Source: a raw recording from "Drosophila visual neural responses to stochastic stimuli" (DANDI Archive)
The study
The authors image neurons of the motion-detection circuit in the optic lobe of living fruit flies during visual stimulation. They alter ion channel expression in single cell types to ask how the timing of excitatory and inhibitory inputs to the direction-selective T4 and T5 cells relates to the speed tuning of motion detection.

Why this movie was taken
It is one of many recordings, from manipulated and control flies, collected to compare the responses of individual cell types. This female fly overexpresses the potassium channel slowpoke in Mi1, an excitatory medulla input to T4. Mi1 neurons carry GCaMP6f (brighter when calcium rises), imaged by two-photon microscopy (930 nm). There is one grey fluorescence panel. The stimulus during this clip is not stored; horizontal stripes or uniform flicker are probably stray stimulus light. The clip is an excerpt (raw frames 4707-5486 of 11576), 4 frames averaged into each, 195 frames over 0-59.69 s, assuming 13 Hz imaging (the series header says 3 Hz, taken as an error). Averaging blurs fast signals. Stored frames appear already motion-corrected, so jumps or black margins may occur; bleaching is not corrected. Contrast is fixed, orientation may be rotated or mirrored, and scale is not recorded.

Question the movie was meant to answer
Does fluorescence in the Mi1 neurons change during the clip, and if so where, when, and together or separately across the field?

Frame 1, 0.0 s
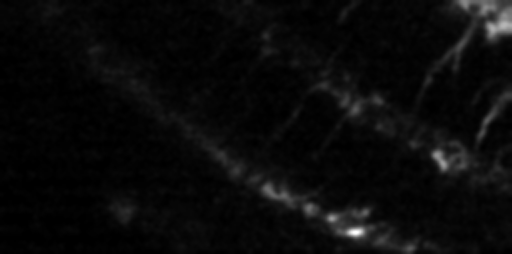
Mi1 neurons relay brightness increases through the fly's medulla, one cell per column of visual space. In other work, each Mi1 arborizes in layers M1, M5 and M9–10. Light hyperpolarizes L1, reducing its inhibitory glutamate release; together with GABAergic and other parallel inputs, this lets Mi1 depolarize [PMC6845231]. Calcium then enters its terminals, which are cholinergic and contact T4 dendrites in M10 [PMC5435463]. This fly's Mi1 cells carry extra slowpoke, a potassium channel opened by depolarization and calcium, which might shorten or dampen their responses. GCaMP6f reports the resulting calcium, not voltage itself.

The arbors form two roughly parallel, beaded bands, probably M9–10 (the longer, sharper one) and M5, with the intense corner patch a likely piece of M1. Thin neurites, one of them forked, cross between layers, as expected of columnar axons, though many leave the imaging plane, so individual cells cannot be traced through all three layers.

At this moment a few varicosities in the two bands are much brighter than their neighbours, and both bands fade toward one end. That could mean higher resting calcium, but uneven GCaMP expression, packing or focal depth would look the same. One frame gives only a baseline: whether columns respond, and whether together or separately, requires change over time.

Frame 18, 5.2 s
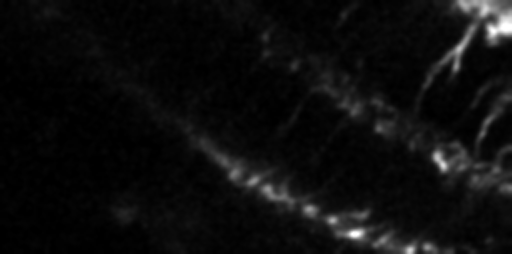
Separate groups of Mi1 columns raise calcium at different times. From about 0.3 to 2.5 s, cells toward the dim end brighten modestly: a pair of M5 varicosities peaks near 1.8–2.2 s along with nearby neurites and the far stretch of M9–10, then fades. Meanwhile the ring-shaped M5 arbor and the neurite reaching it brighten together at 1.2–1.5 s, and a crescent-shaped mid-array M9–10 arbor flares at 3.1 and 3.7 s while most of that band stays low. M9–10 varicosities beside the crescent rise from about 4.0 s, and by 5.2 s the M1 patch, the forked neurite and many M5 and M9–10 varicosities are bright, while the dim end falls below its starting level.

Because M1, M5, M9–10 and the axons between them rise together, calcium probably follows depolarization spreading along whole Mi1 cells rather than entering one terminal layer. Local brightening in different columns' receptive fields, easing inhibition from the L1 pathway in one group and restoring it in another, would explain this, but the stimulus is unknown. A focal shift could contribute, though neurite shapes barely change. The brightest M9–10 varicosity varies far less than the rest, partly because its peak reaches the display limit.

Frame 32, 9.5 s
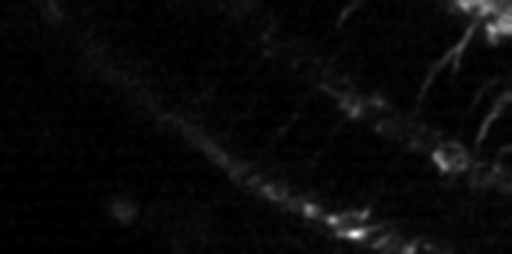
Mi1 calcium stays high in a broad group of columns for about four seconds, flickering as it does so, and then falls. The columns with strong M1, M5 and M9–10 signal remain high to about 6.5 s, dip at 6.8–7.1 s, recover at 7.4–8.0 s, then sink well below their 5.2 s level by 9.5 s. The M1 patch, forked neurite and neighbouring M5 and M9–10 varicosities dim together, supporting cell-wide calcium changes.

Other cells keep different timing. The M5 varicosity pair and its neurite peak at 6.2 s, during the broad response. The faint end of M9–10 is moderately bright at 6.2–7.1 s, low at 7.4 and 8.0 s, and up again at 8.3–8.6 s as the other end starts to dim, but by 9.5 s it has fallen too, so the array ends this interval low almost everywhere. Local light patterns easing inhibition for different times in different receptive fields would do this; the extra slowpoke current could hasten repolarization, but nothing here isolates it. The round profile beyond M9–10 brightens only slightly and briefly near 8.6 s, leaving little sign of a lasting focal shift.

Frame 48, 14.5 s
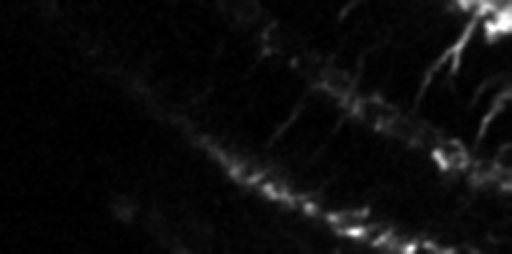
Mi1 columns keep responding separately, first in small local groups and then in a broad one. At 10.5 s the faint stretch of M9–10 brightens while the forked neurite dims; by 11.1 s the neurite, its parallel neighbour and M1 recover briefly. The crescent-shaped M9–10 arbor flares at 11.4 s. The M5 varicosity pair is bright from 11.7 s with its attached neurite, which peaks near 12.0 s, and then fades, consistent with a calcium rise in one or a few cells. Mid-band M9–10 varicosities brighten again, more weakly, at 12.9 s and dim by 13.5 s.

Within the next second M1, the forked neurite, much of M5 and the brighter half of M9–10 rise together, and mid-field axons emerge, while the faint end of M9–10 weakens. This resembles the rise before 5.2 s, in largely the same columns and about ten seconds later, and again suggests depolarization across whole cells, probably from brightening in those columns' receptive fields. The extra slowpoke evidently does not abolish calcium responses, but its effect on timing needs controls. The round profile, modestly brighter at 10.5–11.7 s, has faded again.

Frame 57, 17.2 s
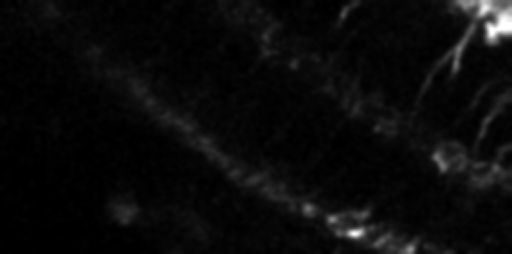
Calcium in the high-signal Mi1 columns stays elevated, with fluctuations, as the dim end becomes more active. After a slight dip at 14.8 s, the forked neurite, its parallel neighbours, M5 and the brighter half of M9–10 climb again to about 16.0 s. Mid-array M5, the mid-field axons and the crescent-shaped M9–10 arbor then weaken first, while M1 and the fork's short branch are still strong at 16.9 s. By 17.2 s these and M5 beyond the ring have dropped too, but within a single frame, so the drop may not be a true end of the response. The faint stretch of M9–10 rises at 16.3 s, sags at 16.6 s, and is strongest at 17.2 s. The M5 varicosity pair brightens briefly near 16.3 s.

A short neurite on the M1 side of M5 also brightens at 17.2 s while the forked one dims, so neighbouring cells keep different timing. Probably local light eases inhibition in one group as it returns in the other. The round profile has brightened again, so focal movement may add to the last step, although the brightest M9–10 varicosity stays sharp, arguing against general defocus.

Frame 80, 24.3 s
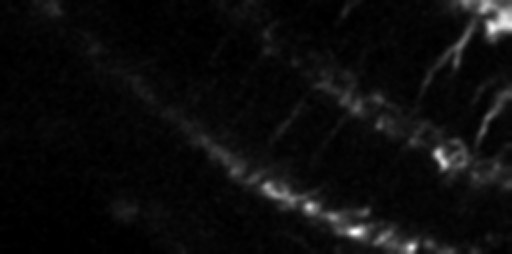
Mi1 calcium in the high-signal columns continues to flicker before it falls, then stays low until another broad rise. M1, the fork, M5 and M9–10 are bright again at 17.5 s, fade by 18.8 s, and surge once more at 19.1–19.4 s, when M1 and the fork are strong while the faint stretch of M9–10 is also high. All then subside, and by 20.9 s M1, most of M5 and the faint stretch are low. The broad response that began near 14 s has thus lasted about five seconds, much like the first one.

By 21.8 s the neurite parallel to the fork rises with the ring-shaped M5 arbor it approaches, as expected if depolarization spreads through whole cells, and by 22.2 s mid-array M5 and the axon descending from it follow. At 23.1 s the parallel neurite and ring stay bright while M1 and the fork dim and faint M9–10 partly recovers. By 24.3 s M1, the fork, M5 and the brighter half of M9–10 are rising together, again about ten seconds after the previous broad onset. That regularity suggests a repeating stimulus.

The fork's short branch dominates at 21.8 s and its long one gains by 24.3 s, so it may be two cells' axons, though small focal shifts could mimic this.

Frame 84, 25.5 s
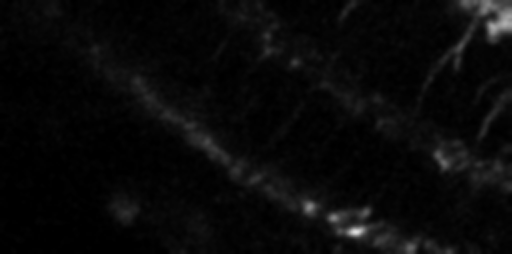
Mi1 calcium signal in the high-signal columns fluctuates sharply early in this broad response. After a brief shared dip at 24.6 s, too short to count as a separate response, M1, the forked neurite and its parallel neighbours recover and stay bright to 25.2 s. Mid-array M9–10 varicosities and the axons crossing between layers recover only partly and are already fading. By 25.5 s M1, both fork branches and the ring-shaped M5 arbor have dropped together, within about 0.3 s.

As they fall, the faint stretch of M9–10 and the M5 varicosity pair with its neurite brighten. Local light could be easing inhibition in one group as it returns in the other, and extra slowpoke current could speed the fall, but a change this abrupt across many cells may also include a focal shift, and GCaMP kinetics and averaging obscure its rate.

The round profile brightens with the dim end, as around 10.5 and 17.2 s, so it may be active itself or share a recurrent focal shift. The brightest M9–10 varicosity dims somewhat but stays sharp, arguing against general defocus.

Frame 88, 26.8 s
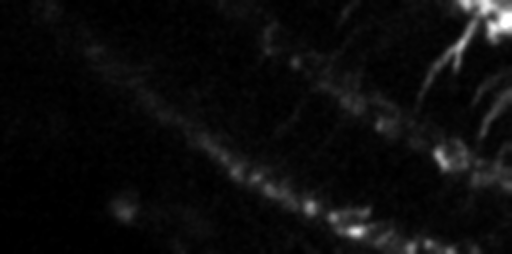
Mi1 calcium remains high in the high-signal columns, since the drop at 25.5 s lasts only one frame. M1, both fork branches, the ring-shaped M5 arbor and its M5 neighbours jump at 25.8 s and relax by 26.2 s. That one-frame rise could be a fast transient or slight focal movement. The firmer rise comes by 26.8 s, when these structures, the parallel neurites and mid-array M9–10 varicosities brighten together, again consistent with depolarization across whole cells.

The faint stretch of M9–10 does the reverse, weakening at 25.8 s, recovering at 26.2–26.5 s and fading by 26.8 s. The M5 varicosity pair and the short neurite on M5's M1 side also brighten in that middle period and then dim. Probably local light eases inhibition in one group as it returns in the other.

The round profile stays bright as the faint stretch fades, weakening the idea that one focal shift drives both.

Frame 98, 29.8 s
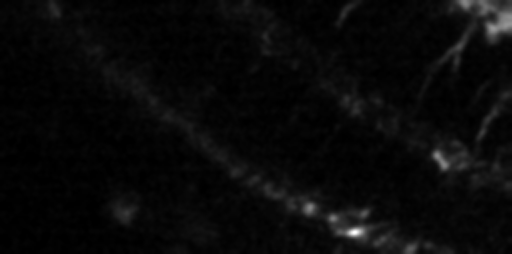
Mi1 calcium stays high in the high-signal columns for about two more seconds, then falls across most of the array. By 27.4 s the mid-array M9–10 varicosities brighten further and two thin axons cross toward them from M5, as expected if the same depolarized cells fill both layers with calcium. These cells, the fork and its parallel neighbours dip at 27.7 s, when the faint M9–10 stretch brightens, and recover by 28.3 s; the dip is brief enough that slight focal movement could explain it.

The decline is clear by 29.2 s, and by 29.8 s M1, both fork branches, most of M5 and mid-array M9–10 are low together and the crossing axons have almost vanished. Broad falls also came near 9 and 19.5 s, so these columns keep a cycle of about ten seconds, roughly half of it high. The faint stretch of M9–10 does not rise strongly in exchange this time, though its far tip and the short neurite on M5's M1 side brighten. Probably inhibition through the L1 pathway has returned over many columns at a change in a repeating stimulus. The brightest M9–10 varicosity stays sharp, so general defocus is unlikely.

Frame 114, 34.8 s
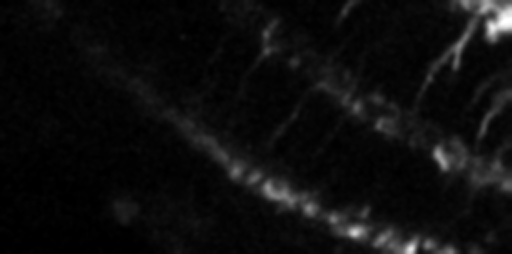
Mi1 calcium stays low over most of the array after 29.8 s, then flickers in a few mid-array cells before a broad rise. An axon crossing from M5 brightens briefly at 30.8 s, with only a slight change in the crescent-shaped M9–10 arbor, and fades by 31.4 s. The crescent then flares at 32.0 s along with M5 arbors and neurites, fades by 32.6 s, and is bright again at 33.2 and 33.8 s, when M5 arbors and crossing axons are also visible. Its activity is thus a series of short responses rather than one sustained one.

The M5 varicosity pair and its neurite start rising at 33.8 s and peak near 34.5 s, slightly ahead of the broad group, whereas at 25.5 s the pair rose with the dim end, so its timing is not tied to either. By 34.8 s, M1, both fork branches, much of M5 and the mid-array and high-signal M9–10 varicosities are all up, again consistent with whole-cell depolarization and again about ten seconds after the last broad onset. Probably light eases inhibition in a few columns before many. The far M9–10 stretch stays weak and the round profile fades, so a uniform gain in signal cannot explain the rise.

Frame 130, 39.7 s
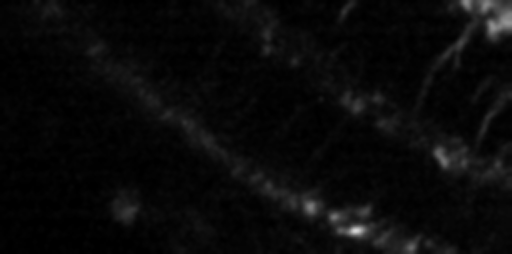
The high-signal Mi1 columns keep calcium elevated for about four seconds, then drop together, while mid-array cells respond only intermittently. By 35.7 s the crescent-shaped M9–10 arbor and the axons crossing from M5 have dimmed, yet M1, both fork branches, the parallel neurites and the ring-shaped M5 arbor stay bright, with the fork's long branch and the neurites beside it strongest at 38.8 s. The crescent returns at 37.5–37.8 s and again near 39.1 s. By 39.7 s the neurites, M1, much of M5 and high-signal M9–10 have all fallen, whereas the brightest M9–10 varicosity stays sharp.

At 36.3 s the faint M9–10 stretch and the M5 varicosity pair brighten while the fork remains high, so the two ends can be active together rather than strictly alternating. Probably local light patterns ease inhibition for different durations across columns. The plateau is the fourth of similar length, so it most likely follows a repeating stimulus. The extra slowpoke evidently does not force every calcium response to be brief, though repeated short inputs could sum into this plateau. The far M9–10 tip changes little as the others fall, and the round profile brightens modestly.

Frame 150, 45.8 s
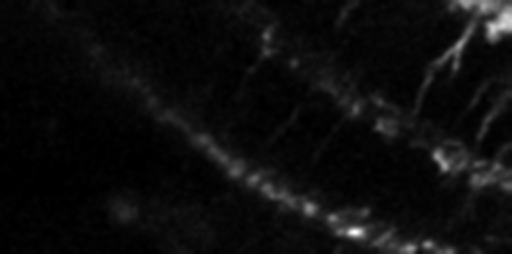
Mi1 calcium rises first in mid-array cells and then, about a second later, in the high-signal columns. While most of the array is still low at 40.6 s, the ring-shaped M5 arbor and the neurite approaching it brighten slightly. At 42.2–42.8 s the crescent-shaped M9–10 arbor and an axon crossing from M5 join in. These cells peak at 43.7 s, when the crossing axon is about twice its usual brightness; M1 and the fork reach only middling levels, and M5 beyond the ring and high-signal M9–10 remain low. Axons and arbors rising together again suggest whole-cell depolarization in a limited set of columns.

M5 beyond the ring and high-signal M9–10 start up at 44.3 s. At 44.9 s nearly all of these cells dim for one frame as the faint M9–10 stretch brightens, so a focal shift may contribute. The M5 varicosity pair and its neurite stay bright and peak near 45.2 s. By 45.8 s M1 and the fork are high, with a longer row of M9–10 varicosities and the M5 arbors beyond the ring, yet the crescent and crossing axon stay below their 43.7 s level.

A uniform gain change cannot produce this reshuffling. Probably light eases inhibition over overlapping but different sets of columns, and the broad group keeps its ten-second cycle.

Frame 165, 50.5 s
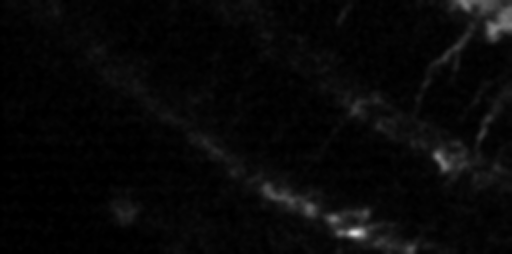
Calcium in the high-signal Mi1 columns goes through three peaks and then drains away, with mid-array cells joining the first and last. At 46.2 s M1, both fork branches, the ring, much of M5 and the crescent-shaped M9–10 arbor are all bright. After easing at 46.8 s, M1, the fork and M5 beyond the ring climb again to 48.0 s, but the crescent stays low and the M5 varicosity pair fades. At 48.6–48.9 s they fall while the faint M9–10 stretch and round profile brighten, an exchange to which focal movement may contribute.

At 49.2–49.5 s M1 and the fork recover strongly and the crescent flares, while varicosities on its dim-end side are weak and M5 beyond the ring declines. From 49.8 s all of these drop, and by 50.5 s M1, the fork and M5 are low and the crescent is fading; an M5 varicosity, the thin axon descending from it and the ring-shaped M5 arbor are the parts that remain visible. Probably inhibition through the L1 pathway returns to most columns at the end of another half-cycle of about five seconds, after local light had briefly relieved it in the crescent's column.

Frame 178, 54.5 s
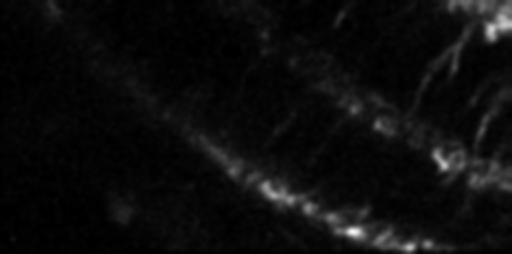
Mi1 calcium stays low in most columns, rises briefly across both ends, then returns to the high-signal group. The crescent-shaped M9–10 arbor is dim from 50.8 s, yet the axon descending from the mid-array M5 varicosity is clear at 51.1–52.6 s and no stronger when the crescent flares at 54.5 s. This mismatch suggests that they belong to different cells.

The faint M9–10 stretch rises from 52.3 s and peaks at 52.9 s. By 53.2–53.5 s M1, the fork's short branch, the M5 varicosity pair with its neurite, and a second crossing axon are also active, though M1 only weakly. Most of these drop by 53.8 s, while the pair lingers. From 54.2 s M1, the fork, M5 beyond the ring and high-signal M9–10 climb as the faint stretch and the pair weaken, once more about ten seconds after the previous broad onset.

Probably light eases inhibition briefly in scattered columns, then over the broad group at the next half of a repeating stimulus. A small focal shift could contribute to the first, weak rise, but not easily to the opposite changes that follow.

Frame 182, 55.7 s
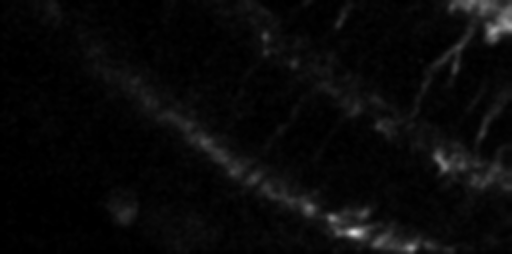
Calcium declines first in the crescent-shaped M9–10 arbor and then, abruptly, in the rest of the high-signal Mi1 columns. The crescent is strong through 54.8 s, falls steadily from 55.1 s and has nearly gone by 55.7 s. The two varicosities on its dim-end side are brightest near 55.1 s, slightly later than the crescent. M1, both fork branches, the parallel neurites and the M5 arbors weaken a little at 55.4 s, then drop together by 55.7 s. The faint M9–10 stretch and the M5 varicosity pair had dipped at 55.4 s, and at 55.7 s they only regain about their 55.1 s level, so activity has not clearly moved to the dim end.

Probably inhibition returns to neighbouring columns at staggered times. The crescent's decline takes nearly a second, which includes GCaMP decay, so it cannot show whether extra slowpoke hastens repolarization. The final one-frame drop is less secure: the round profile brightens as it happens, so a small focal shift could contribute, but less easily to the crescent's earlier, gradual fall.

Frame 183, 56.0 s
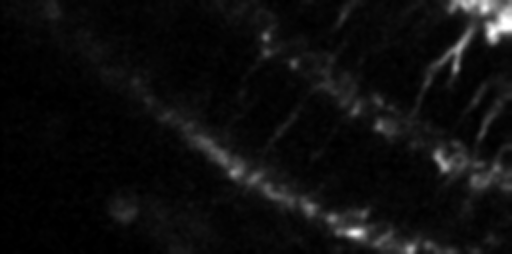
Mi1 calcium signal rises across nearly the whole array within about 0.3 s, so the drop at 55.7 s lasted one frame and the broad response continues. M1, both fork branches, the parallel neurites and the ring-shaped M5 arbor brighten together, and a thin neurite between the fork and its neighbour, barely visible before, emerges. The M5 varicosity pair, the crossing axon that was active at 53.2 s and the M9–10 varicosities on the crescent's dim-end side also strengthen. The faint M9–10 stretch stays high and the round profile brightens, so the two ends are not exchanging signal here. The crescent recovers only partly.

Light easing inhibition over many columns could depolarize these whole cells again, and calcium entry can raise GCaMP6f this fast. However, the fall and recovery both take about a frame, M5 arbors look crisper now, and even the round profile joins in. A short focal shift could therefore have contributed, as it may have at 25.5 s. The brightest M9–10 varicosity changes less than the rest, so the shift, if any, was not uniform. This rebound says little about slowpoke's effect on repolarization.

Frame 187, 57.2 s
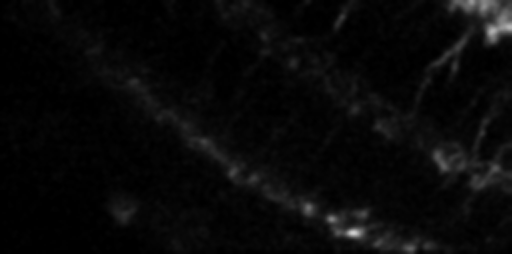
Mi1 calcium declines gradually in some mid-array cells, and the high-signal columns then drop sharply. The crossing axon that was bright at 56.0 s weakens by 56.3 s, while the one descending from the mid-array M5 varicosity becomes clearest at 56.6 s and then fades too. The M5 varicosity pair falls steadily over about a second. M1, both fork branches and M5 beyond the ring flicker but are strong at 56.6 s and still fairly bright at 56.9 s; they and the ring-shaped arbor then drop together by 57.2 s, when the thin neurite beside the fork nearly vanishes.

Probably inhibition returns to the varicosity pair and some mid-array columns before their neighbours, and the gradual part of the fall includes GCaMP decay. The last step is less secure as the end of a response: it takes one frame, and the faint M9–10 stretch and the short neurite on M5's M1 side, both low at 56.9 s, brighten with it, so a focal shift may contribute. The two crossing axons' different timing is better evidence that neighbouring columns act separately.

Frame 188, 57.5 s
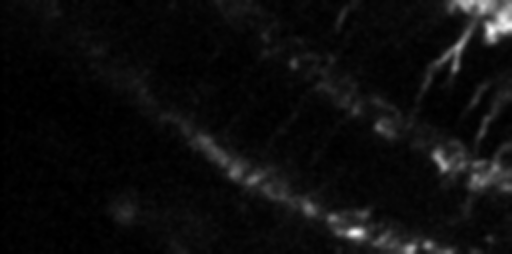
The high-signal Mi1 columns regain signal within about 0.3 s, so the drop at 57.2 s also lasted one frame. M1, both fork branches, the ring-shaped M5 arbor and its M5 neighbours brighten together, as do mid-array M5 and M9–10 varicosities, and a faint crossing axon is visible again. The faint M9–10 stretch and the short neurite on M5's M1 side dim slightly, while the round profile hardly changes.

Light easing inhibition in these columns could produce such a rise. However, the thin neurite beside the fork and a curved process at a mid-array M5 varicosity reappear as distinct structures, and the same two ends traded brightness for single frames at 25.5 and 44.9 s. A small, tilted focal shift may therefore explain part of this step, perhaps on top of real calcium changes; the steady round profile gives it no extra support. One-frame exchanges between the two ends are thus weak evidence for neural alternation; the slower, staggered changes are stronger.

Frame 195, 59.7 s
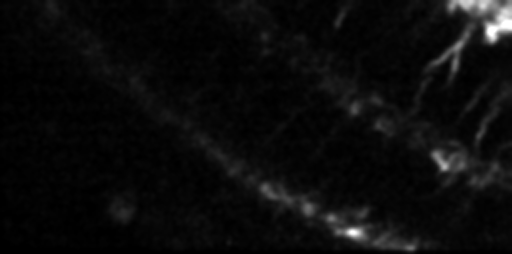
Mi1 calcium appears to pass through small groups of columns while the high-signal columns decline only in part. The M5 varicosity pair and its neurite peak at 58.2 s as the faint M9–10 stretch strengthens, and both then fade. Two axons crossing between M5 and M9–10 are clearest at 58.5–59.4 s and weaker by 59.7 s. At 59.4 s a mid-array M9–10 arbor, probably the crescent, brightens while varicosities on its dim-end side fade, as near 49.2 s. M5 beyond the ring falls to about half over little more than a second, yet M1 stays high and the ring is steady. The fork's short branch and the thin neurite beside it flare at 59.4 s.

Staggered easing and return of inhibition would explain this order. The tissue sits slightly lower in the frame, cutting off the outermost M9–10, so some arbor changes may be focal.

Over the clip, M1, the fork, much of M5 and high-signal M9–10 rise six times, about ten seconds apart, and stay up for roughly half of each cycle, while the ring, mid-array and dim-end cells keep other timing. That regularity points to a repeating stimulus. Without the stimulus record and matched control recordings, slowpoke's effect on timing remains unresolved.

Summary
Mi1 neurons signal brightness increases to T4. In other work, light hyperpolarizes L1; easing of its glutamatergic inhibition, with GABAergic and parallel inputs, lets Mi1 depolarize and take up calcium [PMC6845231], and Mi1 provides cholinergic input to T4 dendrites [PMC5435463]. Here GCaMP6f fills arbors that are probably M1, M5 and M9–10, with axons crossing between them. M1, the forked neurite, much of M5 and high-signal M9–10 brightened together six times, beginning near 4.5, 14, 24.5, 34.5, 44.3 and 54.2 s. Each elevation lasted about five seconds, with fast flicker on top, and alternated with lows near 2, 12, 21.5, 32, 42 and 52 s. Other cells did not follow this cycle clearly: the crescent-shaped M9–10 arbor flared at 3.1, 11.4 and 43.7 s, and the M5 varicosity pair peaked near 12.0, 34.5 and 45.2 s. A repeating stimulus acting on local receptive fields is the likely cause, but it is not stored. One-frame exchanges between the two ends, as at 25.5, 44.9 and 57.2–57.5 s, may include focal shifts. Extra slowpoke did not abolish responses.

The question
Yes, fluorescence in the Mi1 neurons changes, in all three presumed layers and in the neurites between them. One large group of columns changes together, rising and falling about every ten seconds by roughly threefold between its low and high levels. Other columns are separate: the M5 varicosity pair peaks near 12.0 s while that group is low, and at 43.7 s mid-array cells peak before M5 beyond the ring and high-signal M9–10 have risen. The slow cycle is unlikely to be focal, because the ring-shaped M5 arbor, its neurite and the brightest M9–10 varicosity lie among the cycling cells yet barely follow it. Fast, one-frame changes are less certain, because of focal movement and averaging. A ten-second rhythm also appears in other clips of this dataset, from slowpoke and control flies, so it is not a sign of the manipulation. Slowpoke's effect on timing cannot be judged without the stimulus and matched controls.

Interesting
First, the broad group kept a regular cycle of about ten seconds, roughly half high and half low. In two other flies, one a control, different patches cycled at ten seconds in clearly different phases, as local light patterns would produce. Confidence in the cycle is high, in its cause moderate; the stimulus log would settle it. Whether each plateau reflects steady input or summed brief responses needs voltage and calcium imaging of single light steps, in manipulated and control flies.

Second, the M5 varicosity pair and its neurite led the broad group at 34.5 s, stayed bright through its one-frame dip at 44.9 s, and peaked at 12.0 s while it was low. They may belong to one or two columns with receptive fields of their own. Confidence is moderate; receptive-field mapping with local flashes and volumetric imaging could test it.

Third, a round profile beyond M9–10, on the side away from M5, often brightened with the dim end, yet stayed bright at 26.8 s as that end faded. Mi1 somata normally lie distal to M1, so it could be off-target expression, autofluorescence or out-of-plane tissue. Confidence in its identity is low; an anatomical stack and a motion-insensitive red marker would help.

